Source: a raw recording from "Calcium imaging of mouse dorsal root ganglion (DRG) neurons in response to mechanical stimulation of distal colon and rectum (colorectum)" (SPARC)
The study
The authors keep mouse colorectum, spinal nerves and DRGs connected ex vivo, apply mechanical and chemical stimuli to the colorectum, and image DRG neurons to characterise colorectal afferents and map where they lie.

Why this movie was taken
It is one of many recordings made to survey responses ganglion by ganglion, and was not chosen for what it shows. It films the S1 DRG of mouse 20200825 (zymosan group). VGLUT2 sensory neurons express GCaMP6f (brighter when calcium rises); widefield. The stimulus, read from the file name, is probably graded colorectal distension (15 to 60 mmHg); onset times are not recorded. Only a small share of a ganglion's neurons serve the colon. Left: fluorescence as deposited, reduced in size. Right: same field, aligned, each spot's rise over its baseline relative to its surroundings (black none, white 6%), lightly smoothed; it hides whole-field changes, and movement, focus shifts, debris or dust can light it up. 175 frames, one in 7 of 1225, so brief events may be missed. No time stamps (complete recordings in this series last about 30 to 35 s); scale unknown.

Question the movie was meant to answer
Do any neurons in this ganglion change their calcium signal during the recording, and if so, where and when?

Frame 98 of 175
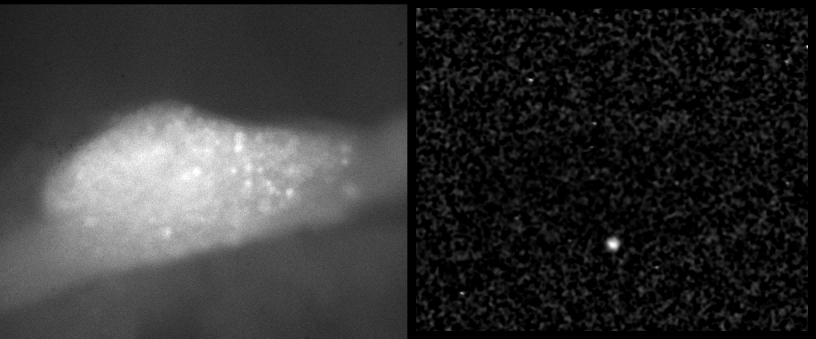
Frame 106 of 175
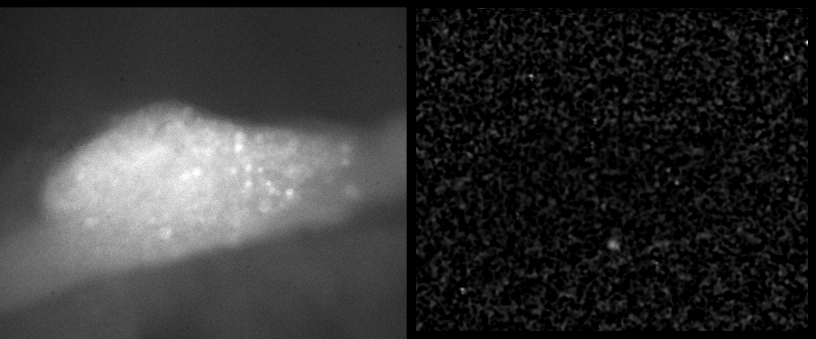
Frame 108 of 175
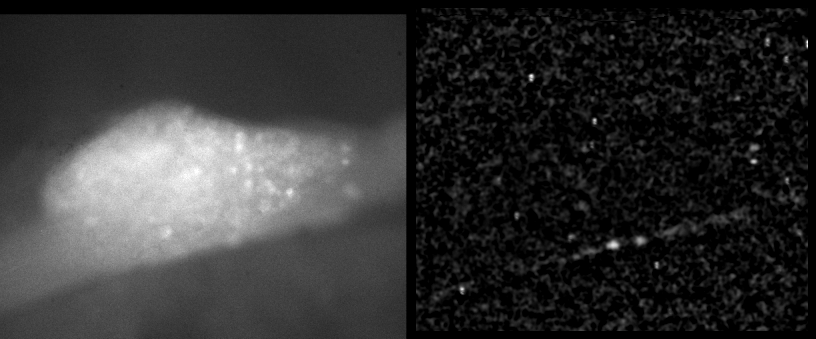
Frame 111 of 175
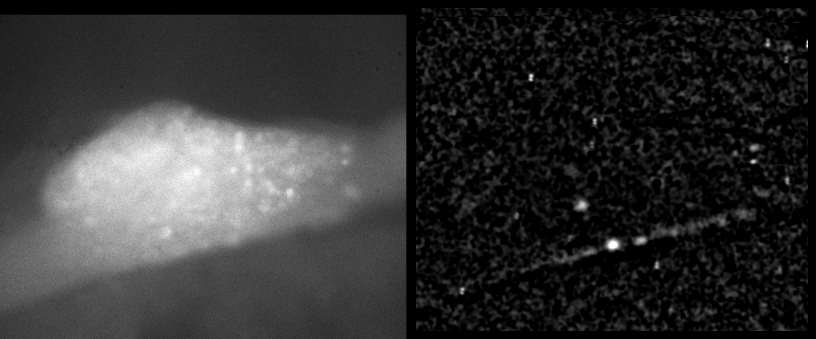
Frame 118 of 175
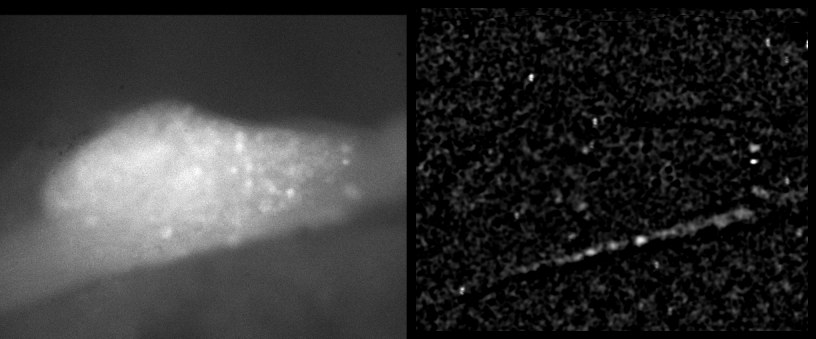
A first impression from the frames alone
Recurrent bursts outlast the inferred stimulus and resume with no ganglion movement. The soma peaks near frames 101, 110 and 125, is quiet from about 130 to 162, then rises from 163, partly fades and climbs again until the last frame. The margin band stays weak or absent during that last rise, so displacement explains it poorly. If the last step ended near frame 130, firing resumes about 6 to 7 s later. After-discharge, spontaneous firing of a sensitised afferent, or activation by gut-wall contractions would each do this and mean different things. This is the best-supported calcium signal in the movie, but its cause is unknown.

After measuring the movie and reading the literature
One nerve cell brightens again after gut stretch
One sensory nerve cell in a mouse sacral ganglion brightened in repeated bursts and did so again about six seconds after the last inferred gut stretch, while the tissue was still, but its activity overall did not follow the stretch periods better than chance.

The test that matters most for a stimulus-related reading came out against it. On the inferred clock, this cell is no more active inside the distension steps than outside: 43 of 81 active frames fall in steps that cover 58% of the movie (circular-shift p = 0.69). The test is weak, with one cell and four regular steps, but it means that distension drive is not established. Tests that cannot be run are a pressure log, gut-wall video, a calcium-insensitive channel, nerve block and a longer recording.

What is seen is solid but small: one cell, one run, one late rise. One soma on the lower margin of this S1 ganglion brightens at frames 101, 110 and 125, and again from 162-163 until the movie stops. The late rise is 3.0%, 19.8 times the spread of the rest of the tissue, and none of 86 margin sites is as high. The ganglion moves by less than 0.1 px between the quiet and late periods. The soma correlates 0.60 with whole-field brightness then, but the field changes by only 0.33%. The raw left panel shows the rise, so the processed display did not make it, and sparse frame sampling is unlikely to.

Two corrections apply. The decline over 131-143 overlaps a margin band in which 9 of 86 sites are as bright, so it cannot be read as calcium alone. The cell is also weakly active at 17-24 and 47-67, and its first large burst starts at 93, before the largest displacement.

The clock is an inference. A saline S1 movie shows four 25-frame displacements, three of whose onsets recur here. Published steps last 5 s, so a frame is about 0.2 s and the late rise starts about 6.4 s after the last step. The first reader's 6 to 7 s holds on that clock.

Repeats are mixed. The same ganglion's other run has no such signal at that position (0.79% at most), though the cell may be out of focus there. Two L2 ganglia show none. One saline S1 ganglion has two spots that brighten after the last step, with slow residual drift. One saline animal hints that zymosan is not required; it does not test its effect. The shear movie cannot be aligned to its stimulus.

The nearest known result is ongoing firing of S1/L6 afferents in rat colitis. What remains new is a single optical example in an ex vivo mouse ganglion, of unknown cause and target. Spontaneous activity is the simplest reading and gut-wall events the main alternative; this movie cannot separate them. The passages of the source-group papers that I read do not report it; figures were unavailable.

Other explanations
1. Movement or focus artefact (0.04 for the late rise). For: no calcium-insensitive channel; margin band brightens with displacement at 105-143. Against: shift change at most 0.07 px, 0 of 86 margin sites as high; correlation with mean margin signal -0.35. Unfavourable: late soma correlates 0.60 with whole-field brightness, but the field changes only 0.33% against about 7% in the raw soma.
2. Unlogged stimulus (0.05-0.1). For: no pressure log. Against: no displacement step after 131 here, in Lyr2 or in the saline S1 movie.
3. After-discharge of step 4 (0.07). For: elevated signal over 131-143. Against: that part is confounded by the margin, and about 18 near-baseline frames (about 4 s) precede the new rise.
4. Gut-wall contraction or residual tension (0.3). For: intact gut; contraction need not move the ganglion. Against: no motion seen, no gut video or pressure. Onsets at 94, 107 and 121 are too few for a rhythm.
5. Spontaneous activity, colonic or not (0.5). For: no excess of activity in the inferred steps. Against: low power; not separable from 4 here.
6. Zymosan sensitisation as cause: untested. The saline S1 transients suggest that it is not required, from one saline animal.

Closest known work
Nearest: PMC7811974 (opened, passages). Rat TNBS colitis, in vivo: spontaneous activity averaging 0.33 Hz in double-labelled S1/L6 C-nociceptors, none in normal rats; the example S1 neuron also responds to colorectal distension. Same: ongoing firing of S1 neurons with gut inflammation. Differs: rat, electrophysiology, another inflammation, SA required 3 min. Left as new: only one optical example in an ex vivo mouse ganglion.
PMC6513768 (opened, passages): same group, mouse line and kind of preparation; 8.3% of 791 colorectal afferents in S1; no post-step resumption in the passages read.
PMC7991386 (opened): same method; evoked responses.
PMC3791392 (opened, passages): mouse colon afferent endings silent when slack, maintained transients under maintained stretch; recorded in nifedipine, from endings.
All other papers were seen only in search results.

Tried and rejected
Activity tied to the step clock: tested and not supported, so my earlier wording "mechanosensitive, probably colorectal" is withdrawn. Movement, focus and field brightness for the late rise: rejected as main cause. Right-panel normalisation at the movie's end: rejected, because the rise is in the raw left panel. Excerpting: one frame in 7 was kept, not averaged; it can hide brief events and distort burst shapes, but cannot easily make a rise lasting 13 kept frames at one soma. Spatial reduction could merge two adjacent cells into one spot. Lyr1 and Lyr2 as simultaneous planes: unlikely, displacements differ about twofold.
My analysis errors and limits: the first shear-movie analysis split the stacked panels wrongly and is replaced by a check. The window detector also fired on negative excursions (13 pixels in main, 55 in the saline movie) and on a weak second main spot (149,196; 0.9%) and a weak Lyr2 spot (0.8%, frame 144); these are not counted. Its pre-step-4 window in the saline movie was swamped by step-edge motion.

